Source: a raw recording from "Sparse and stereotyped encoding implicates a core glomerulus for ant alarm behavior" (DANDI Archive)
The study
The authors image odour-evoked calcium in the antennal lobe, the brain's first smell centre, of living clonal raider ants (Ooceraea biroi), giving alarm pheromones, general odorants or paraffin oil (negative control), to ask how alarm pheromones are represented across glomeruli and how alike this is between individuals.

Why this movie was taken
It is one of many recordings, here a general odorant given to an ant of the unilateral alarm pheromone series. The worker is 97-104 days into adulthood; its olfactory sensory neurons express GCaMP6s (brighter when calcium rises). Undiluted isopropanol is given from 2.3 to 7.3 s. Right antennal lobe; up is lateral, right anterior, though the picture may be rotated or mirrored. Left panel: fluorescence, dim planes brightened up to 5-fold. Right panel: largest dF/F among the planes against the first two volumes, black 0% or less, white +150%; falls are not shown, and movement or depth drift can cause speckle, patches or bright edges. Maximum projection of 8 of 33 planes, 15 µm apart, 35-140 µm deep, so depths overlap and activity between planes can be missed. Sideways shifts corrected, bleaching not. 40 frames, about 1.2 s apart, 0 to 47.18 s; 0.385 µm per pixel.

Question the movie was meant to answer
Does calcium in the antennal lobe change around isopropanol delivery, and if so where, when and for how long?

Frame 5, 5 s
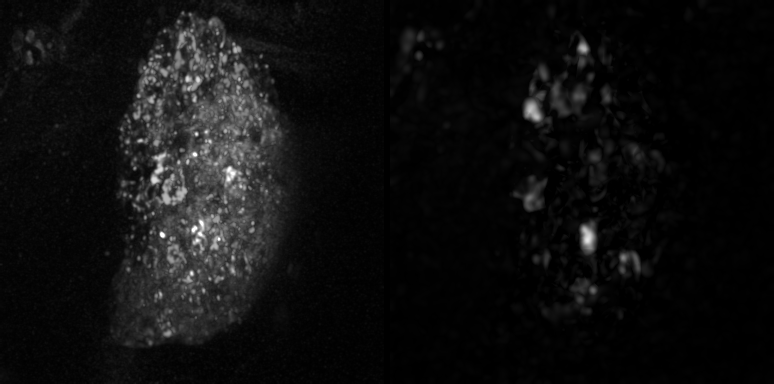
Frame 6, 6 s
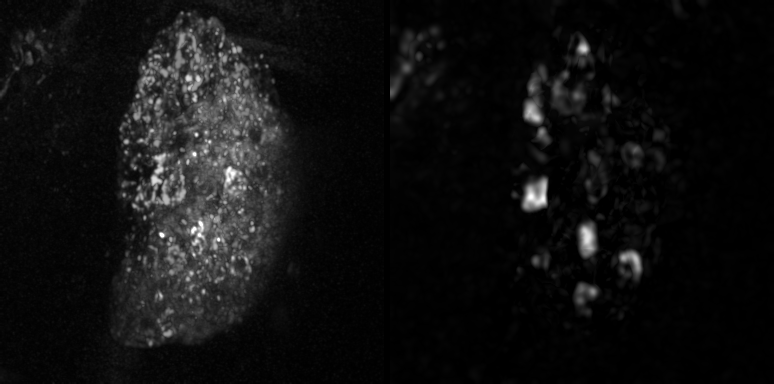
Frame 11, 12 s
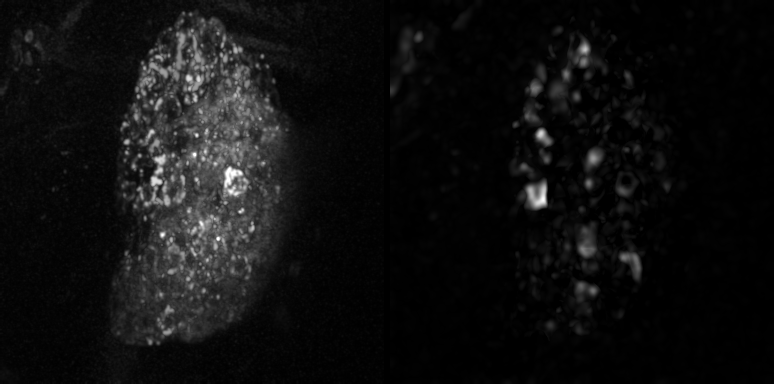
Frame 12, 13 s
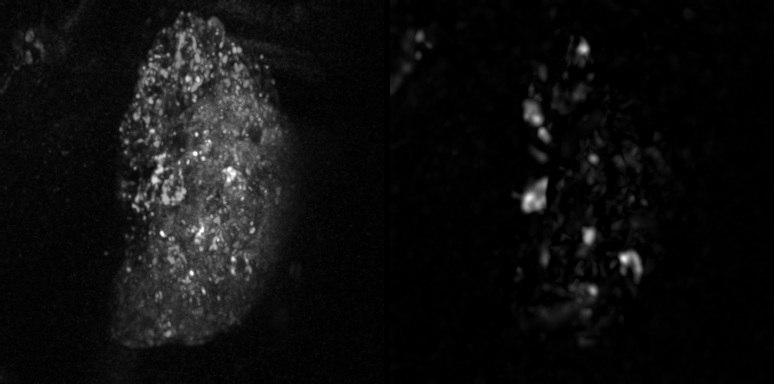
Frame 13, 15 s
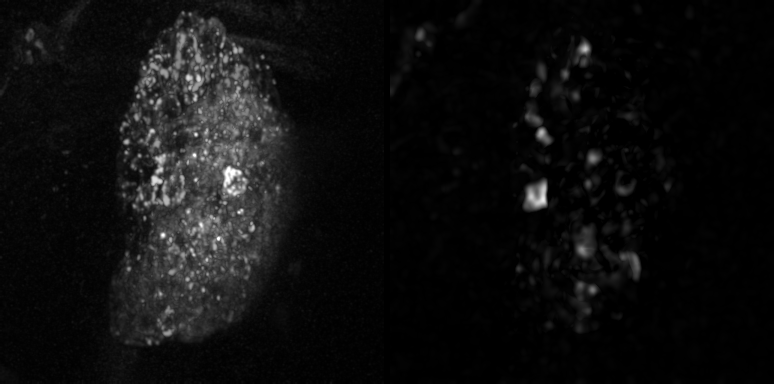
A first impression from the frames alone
Inputs that rise later last longer, the reverse of a simple sensitivity ranking. Frames: the medial site is visible at about 4 s, and the medial, posterior-lateral and lateral-tip sites are strong by 5 s. The latter two are near baseline by 41-45 s. The posterior margin lags by one volume (+50% at 5 s, +135% at 6 s). Its small lateral neighbour appears only around 6-7 s and the central spot around 8-10 s, and these later sites are still raised in well-aligned volumes at 30, 41 and 45 s. Established: if sensitivity alone differed, the more sensitive receptor type should cross threshold earlier and switch off later. Inference: the reverse order suggests slower transduction, odour retention or slower calcium or indicator kinetics at some glomeruli. The anterior-medial arc, fairly late yet falling by 30 s, is a partial exception. Slow drift could lengthen the late group, and sequential plane sampling could produce part of the lag.

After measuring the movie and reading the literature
Ant smell inputs differ in how long they last
After one five-second puff of isopropanol, some smell-input sites in one ant's brain faded within about 20 seconds and a few stayed brighter for over 40 seconds, but tissue drift may add to that, and the idea that late starters last longest did not hold up as a rule.

The tests this claim needs most, three-dimensional registration, per-plane timing, repeat pulses, concentrations and paraffin oil, could not be run, and the ordering repeated in 0 of 2 other ants given isopropanol.

What is seen is one ant in one trial. A five-second pulse of isopropanol raises calcium at nine measured sites, and they do not go dark together. In volumes where the tissue sits in its early-response position, 5 of 9 sites fade with constants of 4-18 s and 4 of 9 with 32-74 s; the longest was omitted by the first reader. At 41-45 s the slow four still read 25-41%. Three of nine exceed the 99th percentile of non-responding lobe (31%); the small neighbour of the posterior margin does not.

Drift weakens even this. Spots that never responded reach 30-105% late. I first took the retained spatial pattern at three sites as evidence of lasting activity, but never-responding boxes retain their own early pattern as well (median 0.70-0.72, against 0.56-0.65). That argument is withdrawn. The baseline-relative, depth-merged maximum projection can therefore create part of the residue, especially at the central spot. The different decay between 18 and 30 s in motion-matched volumes is harder to explain so.

The rule, later in and longer lasting, is weaker still. The reader's seven sites give a rank correlation of 0.79 but were picked because they showed it. Nine give 0.63, and eight without the central spot 0.57 (p 0.076). Twenty automatic sites give 0.24-0.26. In its favour, raw fluorescence over those twenty gives 0.54, and leaving out any one of the nine gives 0.53-0.75. The arc, posterior margin and omitted site half-rise at 5.1-5.2 s yet decay over 14, 34 and 74 s. The posterior margin trails the lateral sites by 0.7-0.8 s, which scanning 33 planes over 1.2 s could produce (inferred).

The mechanism is untested and fits unevenly. Slow transduction or a slow indicator should blunt the rise; the posterior margin climbs from 20 to 80% in 1.1 s, the fastest of eight sites, although the central spot takes 10.7 s. Without a concentration series a sensitivity ranking was not tested.

Prolonged, odorant-specific calcium in receptor axons is known from flies (PMC5960692), as are slow responses that depend on the neuron-odorant pair. What is left as new is a single-ant example with long decay. The source paper could not be opened; in the sister-paper passages read there is no onset-decay comparison. I judge this a new example of known diversity in duration, with an unproven ordering.

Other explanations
1. Depth drift producing the late residue, about 15% as the main cause. For: quiet tissue falls to correlation 0.56 with baseline at 36 s; a non-responding ring rises to 75% and a non-responding spot to 105%; never-responding boxes keep their early pattern as well as the sites do. Against: intermediate decay already differs at 18-30 s in motion-matched volumes, and 3 sites exceed 99% of non-responding tissue. Strongest rival for the central spot and small neighbour.
2. A true late-on, long-lasting class, about 12%. For: small lateral and central sites are late and slow. Against: if the cause were slow transduction or indicator, the rise should be blunt, yet the posterior margin rises 20-80% in 1.1 s, the fastest of the eight sites measured, and the small neighbour in 1.6 s, like early sites' 1.4-1.9 s (limited by 1.2 s sampling). In favour of slowness at one site: the central spot takes 10.7 s.
3. Plane-acquisition lag. Methods give 27.5 planes/s and 33 planes, so up to 1.2 s between depths (inference). It can explain the posterior-margin delay, not the central spot (+3.9 s) or decay differences.
4. Two depths overlapping in the central spot: 25-29% at frames 5-6, 105% at frame 14 in the other motion state. Plausible, untestable with merged planes.
5. Odour lingering in the line: does not by itself explain site differences, but with different affinities would prolong sensitive types; no concentration trace.

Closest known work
Nearest: PMC5960692 (passages read): fly receptor-axon calcium in glomeruli classed on, off or prolonged, odorant-specific, including propanol. Same compartment and kind of signal. Differs: most reach baseline within 20 s; onset order not tested in passages read. What is left as new: only an ant example, one animal, with decay over 32-74 s at 4 of 9 sites.
PMC5696509 (passages read): fly sensory neurons, 99 odorants, eight classes; fast responses return within seconds, slow ones not within the 15 s recording; dynamics depend on neuron-odorant pair. Differs: antenna, 1 s pulses; no onset-decay rule in passages read.
PMC3499765 (passages read): IR neurons reach maximum later than OR neurons and follow long stimuli better, a receptor-type link of slow onset with sustained response. Differs: spikes, stimuli up to 2 s; these ants express the indicator under Orco.
PMC8059884 (passages read): mouse glomeruli vary in onset and duration for one odorant. Differs: glutamate, mitral/tufted cells, subsecond.
PMC11265976 (passages read): same ant line; one glomerulus declines more slowly after 3-hexanone in old ants. Differs: not isopropanol, no across-glomerulus onset relation.

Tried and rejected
Spatial-pattern retention as proof of lasting activity: withdrawn after never-responding boxes did as well. Whole-time-course fits without motion sorting: rejected, because site traces alternate with tissue state. Patch edge as artefact: the posterior-margin patch is cut straight where a brighter resting glomerulus begins, but a new contour appears in the fluorescence panel at frame 6, so the response is real and only the edge is a projection effect. Display saturation: 0-1% of site pixels at ceiling. Resting brightness was listed per site but its relation to decay was not tested. Matching these sites in the same ant's other odours by image shift: no posterior-margin response to either alarm compound, but resting brightness there is 13-22 against about 47 here, so the match is unreliable and unused. Templates with baseline frames 1-2 were redone with frames 3-4 because tissue shifted between frames 2 and 3. Could not be run: three-dimensional registration, per-plane times, repeats, concentrations, paraffin oil.

